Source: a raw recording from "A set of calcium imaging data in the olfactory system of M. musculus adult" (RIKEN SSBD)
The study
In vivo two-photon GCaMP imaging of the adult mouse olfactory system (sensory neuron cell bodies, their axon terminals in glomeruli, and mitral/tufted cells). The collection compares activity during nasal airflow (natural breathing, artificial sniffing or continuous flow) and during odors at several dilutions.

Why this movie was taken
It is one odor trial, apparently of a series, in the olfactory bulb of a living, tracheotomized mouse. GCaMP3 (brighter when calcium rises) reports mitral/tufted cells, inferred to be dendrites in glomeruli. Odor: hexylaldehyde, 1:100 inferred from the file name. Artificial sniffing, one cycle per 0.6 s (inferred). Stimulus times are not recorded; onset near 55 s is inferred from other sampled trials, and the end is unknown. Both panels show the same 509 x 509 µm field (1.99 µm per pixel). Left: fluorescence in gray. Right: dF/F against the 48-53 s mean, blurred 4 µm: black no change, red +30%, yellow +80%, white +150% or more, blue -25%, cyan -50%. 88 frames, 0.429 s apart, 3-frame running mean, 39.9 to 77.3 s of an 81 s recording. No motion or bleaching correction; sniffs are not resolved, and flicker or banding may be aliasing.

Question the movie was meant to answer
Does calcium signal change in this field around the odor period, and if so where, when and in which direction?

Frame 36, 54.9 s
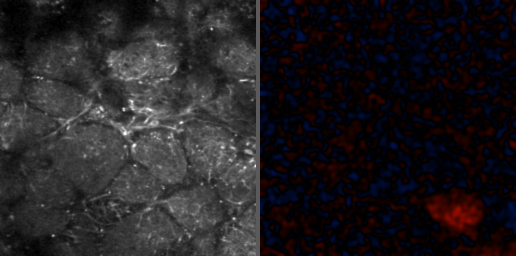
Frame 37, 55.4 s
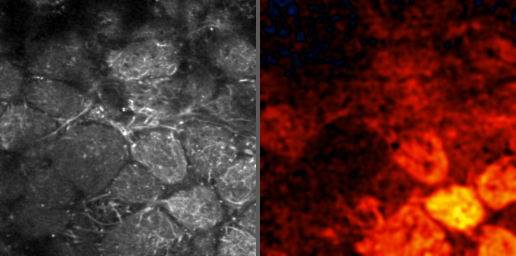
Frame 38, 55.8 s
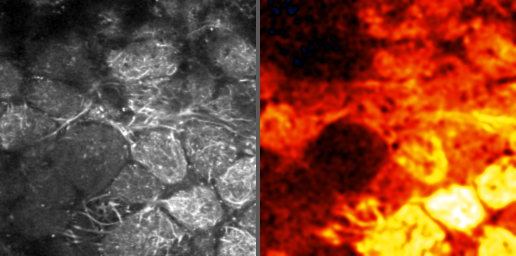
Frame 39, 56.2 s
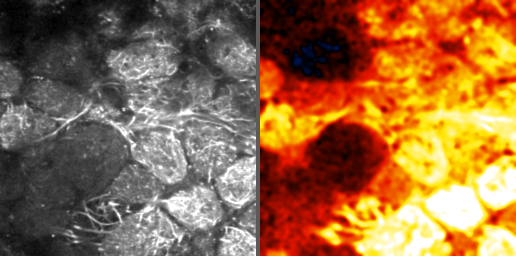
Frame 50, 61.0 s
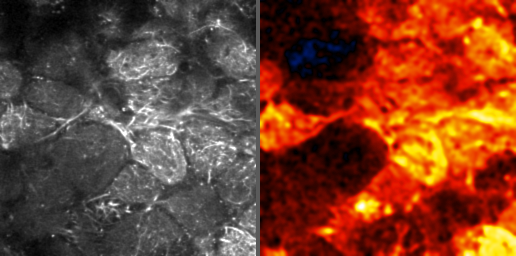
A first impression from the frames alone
Earliest, strongest glomeruli collapse during the odor and return in reverse order; the first responder never returns. Seen: the first responder leads at 54.9 s, reaches about 150%, and is near 10% by 61 s. The right-edge glomerulus and then the large lower one follow. After the shared fall at 67-68 s, the large lower glomerulus refills from about 73 s and the right-edge one from about 74.5 s, while the first responder stays slightly below reference. The summary reports the same order in two other trials. Inference: each glomerulus may have a concentration threshold above which it is silenced, crossed in one direction as odor builds and in the other as it thins. The cause could be sensory neuron block, presynaptic suppression, or inhibition recruited by strong drive. If so, late activity is a re-entry response to falling odor rather than a classical off-response.

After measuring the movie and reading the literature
Two collapsed glomeruli relight seconds after odor response
In one mouse olfactory bulb field, three strongly driven glomeruli lost most of their odor response within about three seconds while neighbors kept responding; several seconds after the response of the whole field fell, two of the three brightened again, the later to collapse returning first in all 3 trials.

The tests that would decide cause cannot be run: no odor trace, weaker dilution, blank or axon-terminal movie of this field was available. The test that could be run, reversed order across the field, did not pass. What stands is narrower than the reader's title.

Seen: three neighboring glomeruli rise to about 160-220% and lose most of that within about three seconds in 3 of 3 trials, while the corner and central glomeruli stay high until a shared fall near 68 s. The large lower glomerulus returns in 3 of 3, five to seven seconds after that fall; the right-edge one in 3 of 3, weakly in trial 4; the first responder in 0 of 3 by 77.3 s. The large lower glomerulus collapses 0.6-0.8 s after the right-edge one and returns 1.2-2.0 s before it in 3 of 3. One further segment collapses just after it and rises earlier still, but from above baseline.

Against a general rule: neither latency nor peak predicts collapse. First responder and right-edge collapse almost together, with the sign reversed in trial 4. About half of collapsed segments return (7 of 14, 7 of 13, 6 of 12), and some that never collapsed rise too. Among returning ones, collapse time does not significantly predict return time (rho -0.71, +0.07, -0.54). Segment 26 collapses and never returns.

Inference: residual odor may re-excite channels that strong odor had shut down. Less kept goes with more late rise, also without the named glomeruli, and in trial 4 lower and right-edge returns come 1.6-2.4 s later although the shared fall shifts at most 0.25 s. But that is one trial against two, and another segment does not shift. A threshold and time-dependent recovery predict the same swap, and an OFF response remains live. Cause, site and residual odor are untested.

The raw handling matters in part. The 3-frame mean can create or erase the first-responder order, and the excerpt ends before 81 s. It does not readily explain collapse, return or the lower/right-edge swap; drift, saturation and repeats were checked.

The source paper could not be read, so whether Figure S4A-B plots this is unknown. The nearest opened work shows mitral/tufted glomeruli that respond less as concentration rises; OFF activity is also published. Left as new is one repeatable pair swapping order within a trial, in one field of one animal. Next: the same field across dilutions with measured odor, recorded for a minute afterward.

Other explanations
1. Circuit OFF or rebound response (about 35%). For: published in mitral/tufted glomeruli and bulb cells; the triangular glomerulus (segment 1) keeps 50-62% and still rises after offset; segment 19 begins to rise soon after the shared fall and keeps its timing in trial 4. Against: LL and RE shift by 1.6-2.4 s in trial 4 while the shared fall hardly moves. Network state could vary the delay.

2. Adaptation or block with time-dependent recovery plus residual odor, no threshold. Part of the best account. Faster adapters recovering later gives the same LL-RE swap, so the swap does not favor a threshold over this.

3. Inhibition recruited by strong drive and released when neighbors fall (about 12%). For: explains non-monotonic glomeruli in print. Against as sole cause: LL and RE return 5-7 s after the neighbors fall.

4. Artefact (under 5% for collapse, return and LL-RE order). Drift is 0.3 px or less, no repeated frames, under 1% saturation. The 3-frame running mean smears about 0.9-1.3 s and could hide or shift sub-frame order, so it can produce or erase the F1-RE order, but applies equally to LL and RE, whose gaps repeat at 0.6-0.8 and 1.2-2.0 s. Row timing was corrected. The 77.3 s cut of an 81 s record can make F1 seem never to return. The movie is a single optical plane, so out-of-plane tissue may mix into the triangular region and segment 19. The dF/F reference cannot create opposite changes in adjacent glomeruli.

5. Second odor delivery near 73 s (about 3%). No stimulus record excludes it; rises are selective and staggered.

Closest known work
NEAREST OPENED: PMC11908152 (passages), Subramanian et al. 2025 preprint. Same: mitral/tufted glomeruli that respond less at higher concentration; nearly half increase then decrease, related to sensitivity and explained by inhibition. Differs: compares concentrations, in awake mice with other odors, and says the decrease is not rapid adaptation. Left as new: within one odor trial, collapse and a late return whose order is swapped for one pair of glomeruli; mechanism is not new or shown.

PMC13066794 (passages): mouse mitral/tufted glomerular and locust ON and OFF ensembles are nearly mutually exclusive, with long OFF activity. Here LL and RE have both an early ON and a late rise. No swapped order in the passages read.

PMC7198493 (passages): sensory neurons lacking OMP burst, fall silent by depolarization and later recover; heterozygous controls keep firing. No bulb imaging in the passages read.

PMC3578271 (passages): juxtaglomerular OFF cells follow offset when duration is varied. Different cells.

PMC4672005 (passages): concentration and adaptation act similarly on mitral/tufted responses; cites Lecoq et al. 2009 for strong peripheral adaptation at high concentration. Lecoq 2009 (PMC6666444) could not be opened.

PMC12236928 and PMC5890244 (passages): sniff-scale suppression of late channels; M72 concentration series. No match in the passages read.

PMC9352350 (passages): a dorsal glomerulus most sensitive to hexanal, near 7E-10 M; identity with F1 not testable.

PMC6397952 (abstract only): mitral/tufted cells signalling concentration decrease.

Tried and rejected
- Earliest or strongest glomeruli collapse: no significant correlation in 3 of 3 trials.
- F1 collapsing before RE: 2 of 3 trials, sub-frame, slightly reversed in trial 4.
- Reversed order across the field: not significant in 0 of 3 trials passing; one trial near zero.
- 'All collapsed glomeruli return': 6-7 of 12-14 segments.
- Return at a fixed delay from the shared fall: disfavored for LL and RE by trial 4; segment 19 goes the other way.
- Drift, repeated frames, saturation: rejected.
- Correction to my first draft: a check had merged F1 and RE into one segment; a check splits them (28 segments) and repeats the kept-against-late-rise test without them.
- Ten searches: no returned title or opening describes swapped-order re-entry; source paper not found.

